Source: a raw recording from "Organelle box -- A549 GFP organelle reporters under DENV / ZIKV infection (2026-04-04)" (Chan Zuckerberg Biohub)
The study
Live human lung adenocarcinoma cells (A549), each well carrying one GFP-tagged organelle marker, were filmed uninfected, with Dengue virus or with Zika virus, one well per condition for this marker. The collection allows organelles to be compared across conditions; nobody chose this field for what it shows, and it may be uneventful.

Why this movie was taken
It is one of nine fields from the Zika virus well (C6). Left: GFP-tagged RPL36, a ribosome marker, as a spinning-disk confocal maximum projection that may not span the whole cell depth (gamma 0.7, fixed contrast; the brightest parts can saturate). Right: label-free phase of the same field, one plane, reconstructed from brightfield. No channel reports which cells are infected. Five frames, at 0, 6, 12, 18 and 24 h after the first; filming began a few hours after virus was added, exact delay and dose not given. 0.352 µm per pixel. Cells can move, divide or detach unseen between frames. Bleaching, drift and focus are uncorrected. Fields of one well may overlap and are not independent replicates.

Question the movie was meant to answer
Do the distribution or brightness of the RPL36 signal, or the shape and number of the cells, change over 24 h in the Zika virus well, and how does this compare with the uninfected and Dengue virus wells?

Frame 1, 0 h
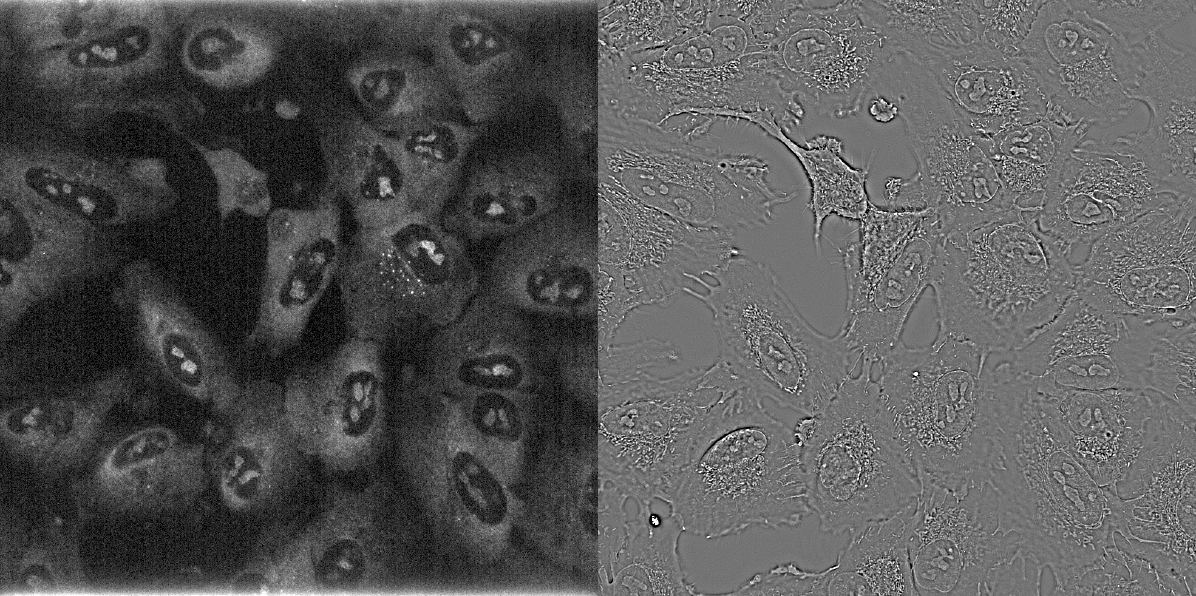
These A549 cells are making and using ribosomes, and RPL36-GFP follows both steps. RPL36, a protein of the large (60S) subunit, is made in the cytoplasm, imported into the nucleus, assembled with rRNA in nucleoli and exported for translation. Here the marker fills one to several compact nucleoli per nucleus, leaves the nucleoplasm dark and spreads through the cytoplasm, as expected if export is fast and mature ribosomes accumulate outside. A faint rim around some nuclei probably reflects ribosomes on the outer nuclear envelope and nearby ER.

Zika virus has a positive-strand RNA genome that host ribosomes translate at the ER, where the virus also remodels membranes into replication sites. The experiment asks whether infection shifts ribosome distribution, nucleolar structure or cell survival.

A few hours after virus addition, most cells are flat and well spread in an incomplete monolayer, with granular cytoplasm and clear nucleoli in phase. Two cells differ. One is compact, with a long, thin process and no bright nucleoli; it may be migrating, retracting or stressed, and its nucleus may lie partly outside the imaged depth. Another holds bright RPL36 puncta beside its nucleus, possibly tagged-protein aggregates or lysosomal material. Neither can be attributed to infection, because no channel reports it.

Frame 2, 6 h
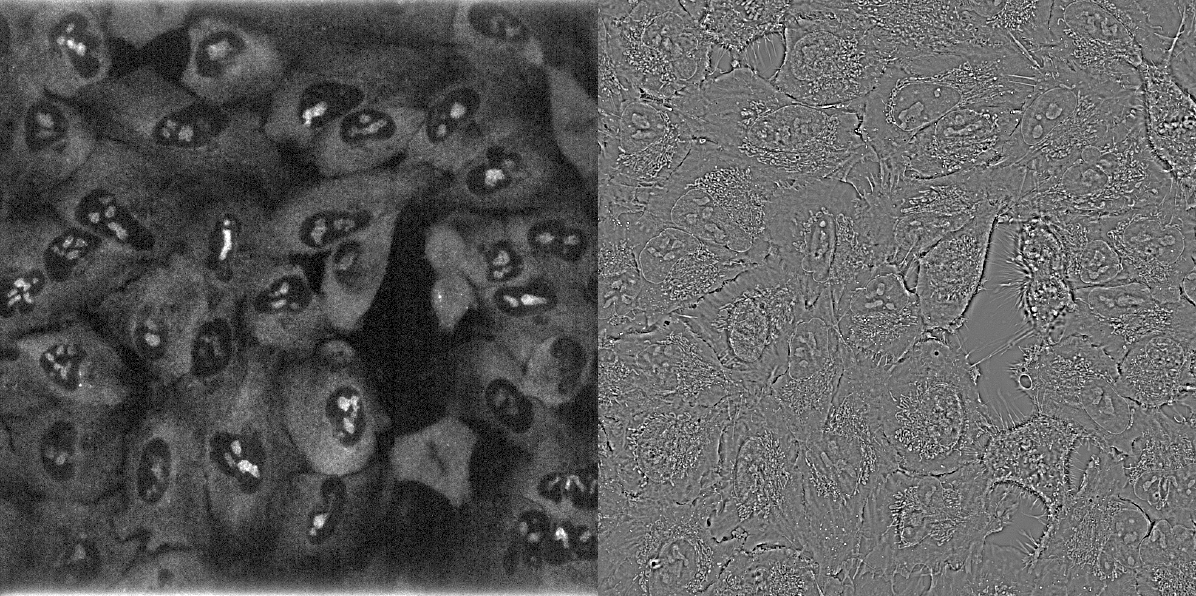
The cells are dividing and the sheet has become denser: nuclei in view rise from about 25 to nearly 40, and most gaps have closed. One compact cell beside the gap has no nucleus or nucleoli. RPL36 fills it evenly except for a narrow central slit, where phase shows a banded bar. This is the appearance of a metaphase plate: the nuclear envelope and nucleoli have disassembled, and packed chromosomes exclude ribosomes. A second cell at the field edge has a similar slit about 10 µm long and is probably also in metaphase. Two small, touching cells on the gap, with thin fibres and diffuse RPL36, also lack visible nuclei and nucleoli, so they are probably daughters finishing division, held by retraction fibres.

Spreading and migration contribute too. Several nuclei can probably be matched to 0 h by shape and nucleolar pattern, and they have moved by different amounts in different directions, up to about 17 µm, so stage drift is not the main cause.

In interphase cells RPL36 remains nucleolar and cytoplasmic, with dark nucleoplasm, so import, assembly and export have no obvious block. Several nucleoli are brighter and others stay dim. This may reflect more subunit assembly or slower export in some cells, but focus or different cells could also explain it. The cell with many perinuclear puncta is no longer identifiable. Nothing here points specifically to Zika virus.

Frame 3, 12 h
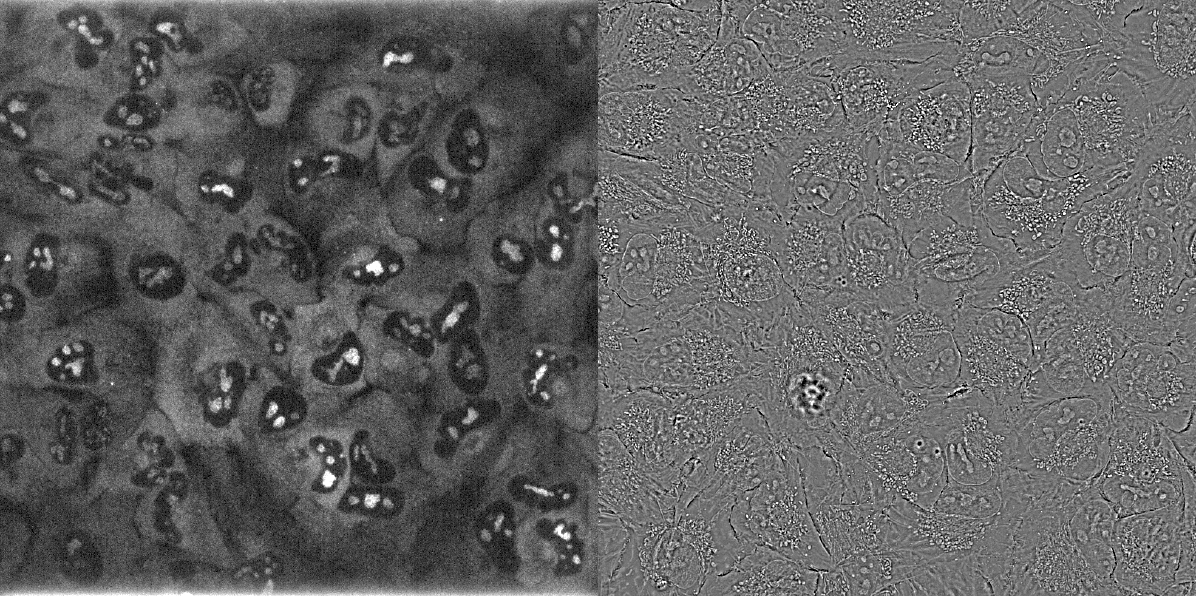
The cells have closed the sheet. No cell-free gap remains in view, and about a third more nuclei are visible. Division, seen in progress at 6 h, must add cells, but probably not that many in 6 h, as A549 cells usually double in about a day, so migration into the gap likely contributes. At least one nucleus with many nucleoli probably lies within a few micrometres of its 6 h position, so a large stage shift is unlikely. The mitotic and small paired cells beside the gap can no longer be identified.

Many nuclei are now indented, crescent-shaped or lobed, where most were oval at 6 h. Some hollows hold RPL36-rich cytoplasm and granules, so ribosomes and organelles occupy the space beside the nucleus. In other work on A549 cells, Zika replication vesicles cluster on one side of the nucleus within vimentin and microtubule cages (PMC13288479), which could press on it. Yet uninfected fields from the same experiment have many similar indented and lobed nuclei once their sheets are crowded, so this shape alone does not indicate infection and crowding is enough to consider first.

Ribosome assembly apparently continues: nucleoli stay distinct, though unequal in brightness, and nucleoplasm stays dark. One compact, strongly refractile body in phase overlies an intact nucleus with normal-looking nucleoli, so it is probably a dying cell or debris on the sheet.

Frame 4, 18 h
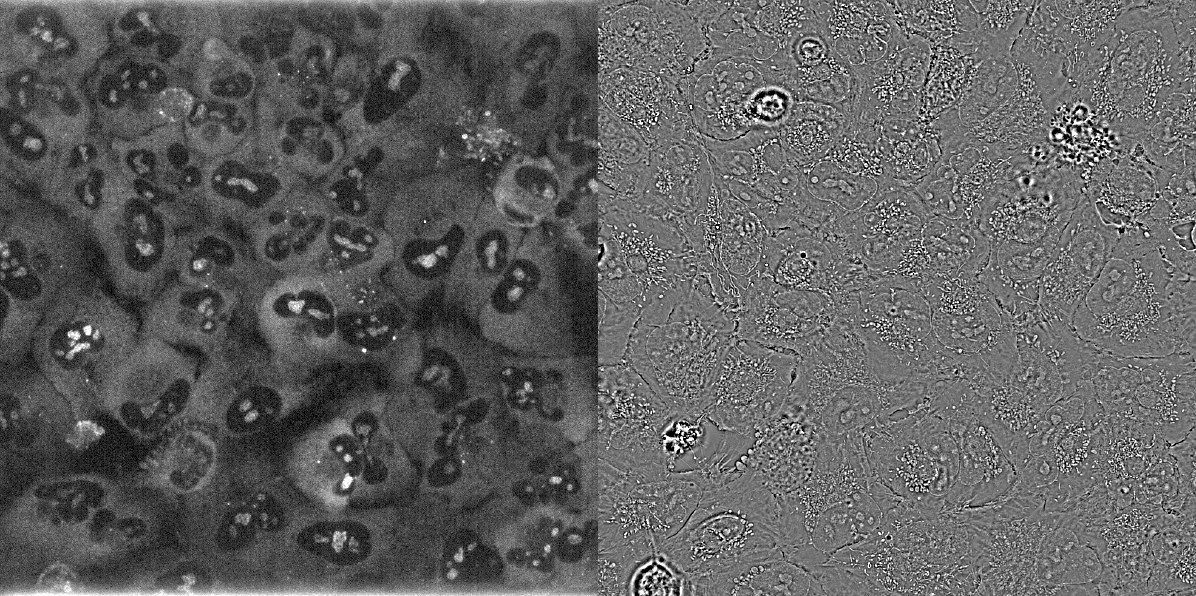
Some cells are now dying and the sheet is loosening, while most survivors keep their nucleoli. Refractile rounded bodies and granular clusters appear in phase. Two clusters coincide with bright, clumped RPL36, which suggests ribosome-rich remains of collapsed cells; one lies beside a newly opened gap. Nearby, a compact cell with a fringed margin, a mottled interior and no clear nucleoli is probably retracting or dying. A few nuclei, recognisable by their nucleolar pattern, have barely moved since 12 h, so stage drift alone does not explain this.

Nuclear deformation has progressed: many nuclei are deeply lobed or look split into several RPL36-poor bodies, some without nucleoli. These could be lobes, micronuclei or cytoplasmic vacuoles, which Zika induces in other cells (PMC7697661). Crowded uninfected cells also include split and lobed nuclei, so only the abundance here might be unusual. Small RPL36 puncta are also more common in the cytoplasm than at 12 h, perhaps aggregates or lysosomal material.

Virus-induced damage fits the deaths better than crowding or imaging stress does: uninfected fields filmed the same way show no comparable dead-cell clusters at 18 h, though they come from a single well and are somewhat less crowded. Persistent nucleoli and dark nucleoplasm argue against a general collapse of ribosome assembly.

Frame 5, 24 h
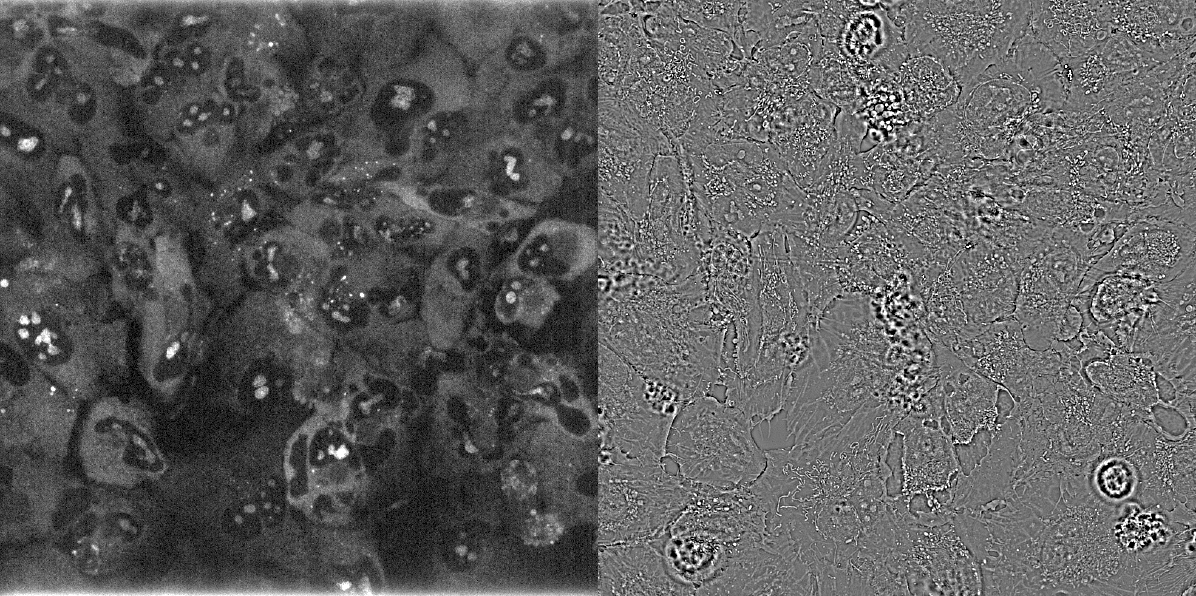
The culture is now losing integrity: more cells retract or die, while many survivors keep nucleoli and dark nucleoplasm. Phase shows more refractile bodies and granular clusters, several overlying clumped RPL36, and sharp retracted edges border new gaps. Some cells are compact with bright cytoplasm, probably because ribosomes are packed into a thicker body rather than newly made.

One nucleus, recognisable by its paired nucleoli and faint third spot, has stayed nearly in place while the cytoplasm around it dimmed by about a third since 18 h, continuing a fall from 12 h; it remains only modestly brighter than the nucleoplasm. Fine fibres fan out there in phase, so the cell has probably spread thin beside retracting neighbours, though ribosome loss or focus could contribute. Another persisting nucleus keeps its many bright nucleoli. Some are round, as some already were at 12 h, and the largest is still irregular, so there is no clear sign of the rounding that blocked rRNA synthesis can cause (PMC9385865).

Nuclei remain folded. One cell has large RPL36-poor compartments around its nucleus; at least one matches a smooth, sharp-edged space in phase, which fits a vacuole better than a nuclear lobe. Cytoplasmic puncta are more widespread. Late Zika cytopathic effect is the likeliest cause of the deaths, because three uninfected fields lack such clusters at 24 h. It is not Zika-specific: a Dengue field also has refractile dying cells, and some of its cells are filled with vacuoles.

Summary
A549 cells import RPL36 into the nucleus, assemble it into 60S subunits in nucleoli and export those subunits to the cytoplasm, where ribosomes translate host mRNA and, in infected cells, the Zika genome. At 0 h the marker showed this layout in flat, incompletely confluent cells: bright nucleoli, dark nucleoplasm and diffuse cytoplasm. By 6 h the sheet was denser and cells were dividing: one or two were in metaphase, with RPL36 excluded from a central chromosome plate and no nucleoli, and a small touching pair was probably finishing division. By 12 h the sheet had closed through division, spreading and migration. From 12 h many nuclei were indented or crescent-shaped, and some hollows held RPL36-containing cytoplasm. By 18 h many nuclei were deeply lobed, RPL36 puncta were more common, and refractile bodies and clumped remains suggested cell death. By 24 h retraction and probable death had spread and gaps had reopened. Most surviving cells still had distinct nucleoli, so ribosome assembly probably continued while cell architecture failed. Virus damage is the likeliest cause of the deaths, but no channel identifies infected cells.

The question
RPL36 keeps its basic nucleolar and cytoplasmic pattern from 0 to 24 h, but puncta and clumps increase at 18 and 24 h. Nucleolar brightness varies widely between cells. Cytoplasmic brightness becomes uneven by 24 h, but cell thickness, focus and bleaching prevent reading this as ribosome gain or loss. Nuclei in view roughly double from 0 to 12 h; later lobing makes counts unreliable, and this field cannot give a death rate. Nuclei deform from 12 h, and cells round or retract at 18 and 24 h.

The other wells separate two of these changes. Refractile dead or rounded bodies reach about seven here and six in another Zika field at 24 h, about three in one Dengue field and none in three uninfected fields. Indented and lobed nuclei, in contrast, are also common in crowded uninfected fields, and most nuclei in the less crowded second Zika field stay oval. Death and retraction therefore go with the infected wells, while much of the nuclear bending may come with crowding. The nucleolar and cytoplasmic RPL36 layout is similar in all three conditions. With one well per condition, this is a comparison of fields, not a tested difference.

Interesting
1. Nuclei bend by 12 h, before death is widespread. Zika replication vesicles cluster beside A549 nuclei in a vimentin and microtubule cage (PMC13288479) and may push on them, but uninfected crowded cells bend too, and vimentin gathers in the hollows of misshapen nuclei in uninfected cancer cells (PMC11647624). The deformation is clear; a viral cause is doubtful without more evidence. Staining for Zika envelope protein or dsRNA, vimentin and lamin, in density-matched uninfected cells, would test this.

2. RPL36 puncta become widespread by 24 h, but one cell already had many at 0 h, and in another Zika field one cell appears to keep dense puncta from 0 to 24 h without dying. Infection may not be their only cause, nor do they mean imminent death. They could be lysosomal ribosomes, tagged-protein aggregates or stress-related bodies. I am fairly sure of the increase from 12 to 24 h in this field, not of their identity. LAMP1, G3BP1 and 28S rRNA co-labelling would separate these options.

3. Nucleoli persist in deformed nuclei, and one nucleus followed from 12 to 24 h keeps many bright ones. Assembly may outlast cell shape, or old nucleoli may remain after rRNA synthesis slows. Persistence is clear; activity is unknown. A short 5-ethynyl uridine pulse with a viral antigen stain would measure nucleolar transcription in infected cells.

